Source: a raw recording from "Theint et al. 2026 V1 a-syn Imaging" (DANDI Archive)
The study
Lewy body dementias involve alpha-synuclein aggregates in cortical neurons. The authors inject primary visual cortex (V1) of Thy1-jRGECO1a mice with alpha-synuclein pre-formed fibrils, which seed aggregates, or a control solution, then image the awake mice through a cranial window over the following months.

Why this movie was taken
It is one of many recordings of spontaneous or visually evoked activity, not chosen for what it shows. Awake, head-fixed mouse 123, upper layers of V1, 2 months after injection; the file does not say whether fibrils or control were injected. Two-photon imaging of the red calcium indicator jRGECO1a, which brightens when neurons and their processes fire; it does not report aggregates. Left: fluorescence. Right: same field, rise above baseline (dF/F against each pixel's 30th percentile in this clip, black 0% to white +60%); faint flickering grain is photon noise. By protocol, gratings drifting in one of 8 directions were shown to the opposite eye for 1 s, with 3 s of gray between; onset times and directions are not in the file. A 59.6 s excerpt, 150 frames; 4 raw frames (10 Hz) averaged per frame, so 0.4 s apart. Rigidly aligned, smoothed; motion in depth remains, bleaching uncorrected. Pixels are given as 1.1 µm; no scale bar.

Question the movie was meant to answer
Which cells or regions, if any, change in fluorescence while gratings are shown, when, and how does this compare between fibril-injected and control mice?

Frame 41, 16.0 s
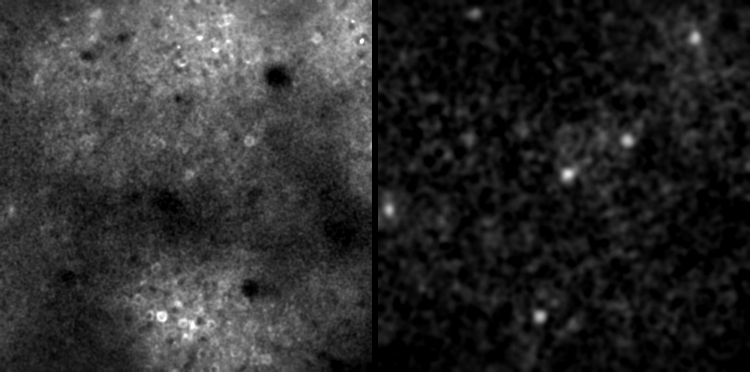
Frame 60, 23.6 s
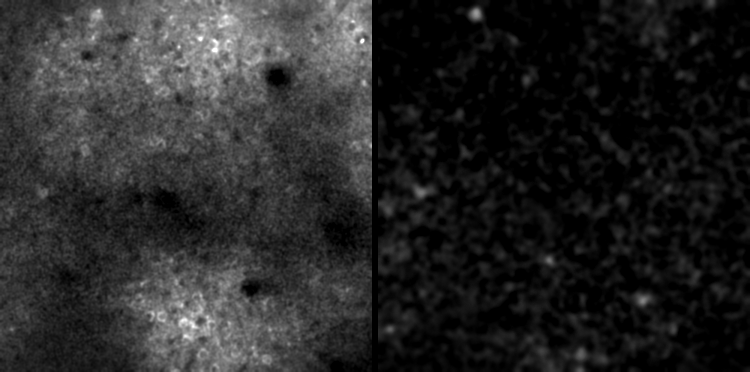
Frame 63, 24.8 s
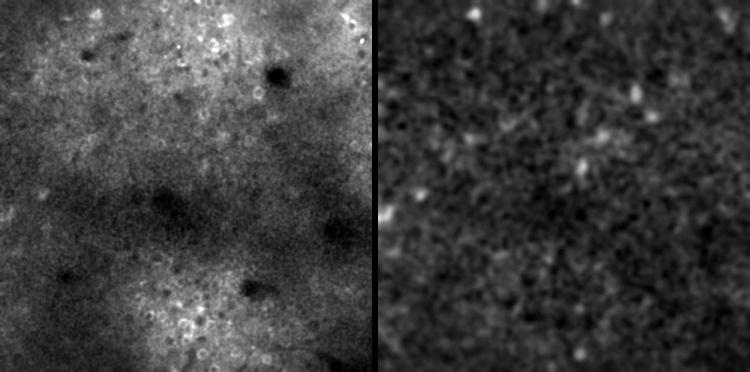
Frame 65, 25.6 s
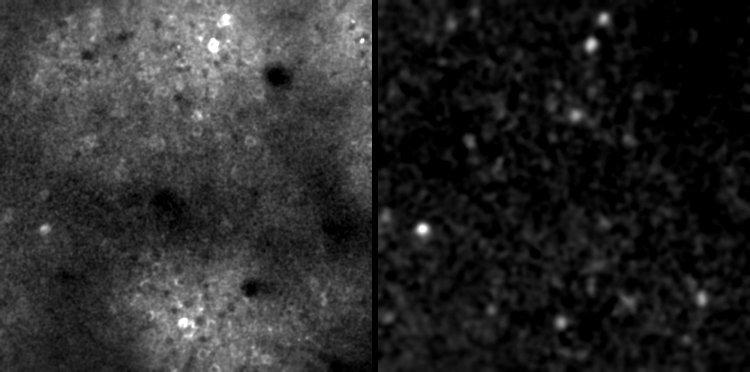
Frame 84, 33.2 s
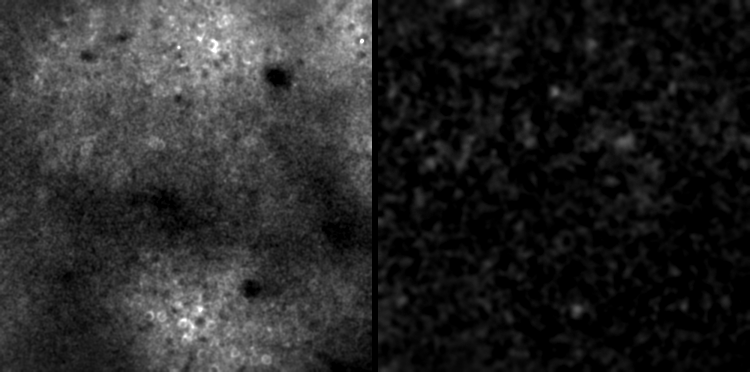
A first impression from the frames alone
One pair of neurons fires at two fixed slots of a 32 s sequence, one reliably and the other with variable strength. Seen: the same two positions are active at 13.6, 25.2-25.6, 45.6 and 57.6 s, spaced about 12, 20 and 12 s, so each slot repeats after 32 s (eight gratings). The below-band cell is very bright every time. The inner cell is very bright at 13.6 and 57.6 s but weak at 25.2 and 45.6 s, so its strength does not follow the slot. My notes did not recognise the inner cell as shared by all four. Inference: the pair may share stimulus preference while the inner cell's gain depends on internal state. The slots are three positions apart; if directions advanced in 45 degree steps, these would be 135 degrees apart, not the opposite directions expected of a cell tuned to one axis. A shuffled but fixed order, or untypical tuning, could explain this.

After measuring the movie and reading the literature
One steady, one fickle neuron under repeated gratings
In one minute of moving stripes, one mouse brain cell answered four of fifteen presentations with nearly equal strength, while a second cell clearly joined in at only two of those four and also fired at another; such uneven responses are ordinary for visual cortex.

Neurons in visual cortex prefer certain stripe directions, and even a preferred stimulus evokes a different amount of firing each time. The first reader proposed that two cells share two places in a 32 s stimulus series, one steady and one fickle. The steady cell holds; the pairing holds only in part.

Against the claim first. The upper cell clearly accompanies the lower one at two of the four named times. At 45.6 s its response (26%) lies inside the gray-period range (up to 30%), and at 25.2 s (38%) it is, after unmixing neighbours, no larger than at two unrelated gratings. It fires strongly at 17.2 s, which the first reader missed. The spot is crowded, with at least three other sources within 13 pixels.

The field brightens with a 4 s rhythm, as the protocol predicts. The lower cell is strong at 4 of 15 gratings, 13.2, 25.2, 45.6 and 57.6 s, at 66 to 89% above baseline with 12% variation, and its image is the same each time. The upper cell's variation is about four times gray-period noise, so it is real.

Is there a 32 s sequence? This clip alone does not show it: one of seven trial pairs carries the effect, and nothing remains without it. In two other mice the population pattern returns after eight gratings in seven of seven pairs each, and two black-screen movies show none. The same mouse at 8 months is negative, and too few cells is not a sufficient reason. I put a fixed order in this recording at about 0.7. In mouse 284 slots four apart match best of 105 pairings, as opposite directions would, but not in this mouse (rank 62), so a 135 degree spacing is inference.

Uneven responses are common: 46 of 68, 69 of 142 and 85 of 124 strong responses in three mice have no match 32 s away, though chance high trials and spontaneous events inflate these counts. Among matched responses the upper cell is in the most variable quarter. Such variability is long established, most closely in PMC4040453 and PMC509408. Gain set by internal state is plausible (PMC13082715) but untested: no running or pupil record exists here, and each slot repeats at most once. Averaging and smoothing cannot create the repeat but do blend neighbours. The injection group is unknown, so nothing bears on alpha-synuclein. The source paper could not be opened.

The stimulus log and the full 150 s recording would settle both the order and the steady cell's tuning.

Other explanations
1. Randomised order in this recording with a chance match. Four active slots of 15 give two lag-8 pairs in 1.5% of draws, before allowing for picking this cell. For: the clip without slots 6/14 and the 8-month movie show no recurrence. Against: 2 other mice have it. About 0.25.

2. B's changing strength is a mixture of cells. For: at least three sources within 13 px, and unmixed slot 6 is no larger than slots 8 and 12. Against: the three strong events share B's shape (r 0.91-0.96) and still differ in amplitude, and slot 4 (0.69) against slot 12 (0.33) differs too. About 0.1 as main cause; it does undermine the weak shared events.

3. Gain set by arousal, running or eye position. Known in V1; untestable here. A stays constant while B varies, so not one gain common to both. About 0.25 as a contributor.

4. Axial motion. Lateral shift at most 0.2 px and similarity nearly flat, A stable; depth motion is not measured directly and similarity is lowest at B's largest event. About 0.05.

5. A is two overlapping cells. Event images r 0.91-0.97. About 0.05.

6. Fibril effect. Group unknown; variability also occurs in the two other mice. No evidence.

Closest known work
Nearest: PMC4040453 (opened; Montijn 2014): two-photon mouse V1, 8 drifting directions x 10 repeats, trial-to-trial reliability (Fano about 1.4). Nearly the same measurement; differs in anaesthesia, dye and many repeats. Nothing about B's variability is left as new.

PMC509408 (opened; Carandini 2004): identical gratings give highly variable V1 firing, SD about equal to mean; cat electrophysiology.

PMC13082715 (opened): running can change the gain of part of a V1 neuron's tuning; two-subunit cells are predominantly 180 degrees apart. Left as a lead only: A's non-opposite slots.

PMC9981605 (opened): predictable grating sequences alter V1 gain in awake mice; faster sequences, different question.

PMC8643497 (opened): alpha-synuclein cortical imaging; the passages returned hold no visual-response reliability.

PMC7092962 and PMC5289925 (not opened): V1 responsiveness with depth; stability of locomotion modulation.

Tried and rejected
Proving the 32 s order from this clip alone: failed; without slots 6/14 nothing remains (p 0.13), and thresholded coincidences give p 0.08.

Explaining the negative 8-month movie by its small number of spots: not supported by subsampling.

Two overlapping cells behind A: rejected. Saturation and lateral shift: rejected.

Transferring the order across mice by raw frame number: inconclusive at every cyclic shift, and response phase differs between sessions.

Opposite-direction signature in this mouse: absent (rank 62 of 105).

Not run, because the data are not available: stimulus log, running, pupil, the full 150 s.

